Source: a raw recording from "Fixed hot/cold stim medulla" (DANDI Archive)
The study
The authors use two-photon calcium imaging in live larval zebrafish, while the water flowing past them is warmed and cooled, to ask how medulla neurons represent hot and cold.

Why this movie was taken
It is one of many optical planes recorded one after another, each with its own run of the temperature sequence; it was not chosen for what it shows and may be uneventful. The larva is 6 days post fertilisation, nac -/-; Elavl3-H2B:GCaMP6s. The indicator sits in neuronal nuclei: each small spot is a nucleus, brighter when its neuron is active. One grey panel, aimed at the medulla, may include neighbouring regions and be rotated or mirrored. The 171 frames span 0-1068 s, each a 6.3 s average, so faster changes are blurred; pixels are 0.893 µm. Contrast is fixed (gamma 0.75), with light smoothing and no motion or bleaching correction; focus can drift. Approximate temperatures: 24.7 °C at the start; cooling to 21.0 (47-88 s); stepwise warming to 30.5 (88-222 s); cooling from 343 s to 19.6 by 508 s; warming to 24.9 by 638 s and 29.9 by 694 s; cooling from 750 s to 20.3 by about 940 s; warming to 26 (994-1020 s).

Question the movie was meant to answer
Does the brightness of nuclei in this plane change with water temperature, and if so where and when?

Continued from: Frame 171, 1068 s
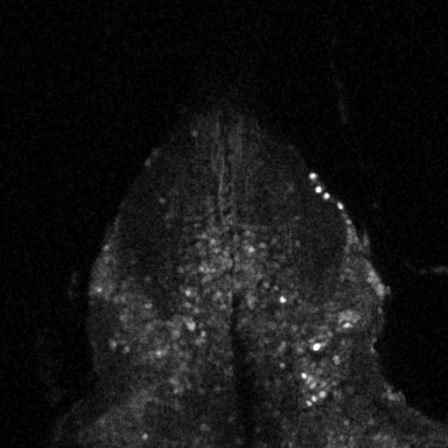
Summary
Hindbrain circuits receive temperature signals, and H2B-GCaMP6s reports recent firing as nuclear calcium. Neurons here were patchily active at baseline. A burst across the whole field at 50–57 s, with tissue movement, opened the first cooling; small medial groups on both sides then stayed bright until the water was coldest, at 88 s. Candidate heat neurons bright at 214–220 s faded within about 20 s although the water stayed warm.

The clearest response came during the long cooling. Transverse medial rows on both sides lit up at 352 s, while the water was still about 29 °C, and grew brighter to 433 s. One row stayed bright to 515 s while the other weakened, and groups beside the cleft faded early, probably by adapting. By 603–641 s, during warming, the rows were quiet. The last cooling was slower, and the rows were weak until the water fell below about 23 °C; they were strong at 923–955 s. Three neurons stayed lit to 986 s in the cold hold, and no bright rows remained at 1049–1068 s. This suggests that cold sustains their firing and that fast cooling recruits them early.

The imaged depth followed the rate of temperature change, which hid the moments when firing stopped.

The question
Yes for cooling and cold, with limits. Medial nuclei on both sides of the midline, especially the transverse rows near the cleft opening, brighten at 352–515 s and 923–986 s, and more weakly at 63–94 s. Depth does not explain this: within a matched range of depths, the row beside the compact flank group is about twice as bright at 19–21 °C as at 25–31 °C. It had three times the brightness at 484–502 s that it had at 603–641 s. The compact flank group stays bright in heat and cold, but is about a third brighter in cold, a modest effect that could be partly shared across the field. A neighbouring plane of the same fish also brightens in both later cold periods, though it has depth shifts too.

No broad, sustained heat response appears. One medial neuron at 1018–1042 s is only a candidate for warming. Cold level explains the rows best at matched depth, but the early start at 352 s and the weaker rows during slower cooling point to a contribution from cooling rate. Rows in similar places were also bright at 729 s, before cooling.

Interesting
1. The rows were recruited at about 29 °C when the water cooled at 5.4 °C per minute, but stayed weak at similar temperatures and depth when it cooled at about 3 °C per minute, becoming strong only below about 23 °C. They may combine cooling rate with cold level; habituation is an alternative. Confidence is moderate for the difference, low for the cause. Repeated ramps of varied rate and order, with volumetric imaging and cell registration, would test it.

2. Neurons in one medial half were active largely alone while the water was steadily warm: the half away from the compact flank group at 245 s and 729 s, the other half at 270–289 s. In other work, rostral hindbrain populations alternate between sides and set gaze and turning direction [PMC5608914], so these could be turning commands. Confidence is moderate for 245 s and 270–289 s, low to moderate at 729 s because the tissue moved, and low for the function. Simultaneous tail or motor-nerve recording would test it.

3. Two kinds of movement appear. The slow one brings the parallel midline borders into view within about 10–20 s of each warming and moves the opposite way during cooling, tracking the rate of temperature change rather than temperature. It recurs in other planes of this fish, so thermal expansion or bending of the mount is likelier than swimming. The fast one comes with brief widespread brightening (50–57, 509–515 and 729 s) and could be swim attempts. Confidence is high for the temperature link, moderate for thermal expansion and low for swimming. A temperature ramp with a fixed sample, tail tracking and a calcium-insensitive nuclear marker would separate these.

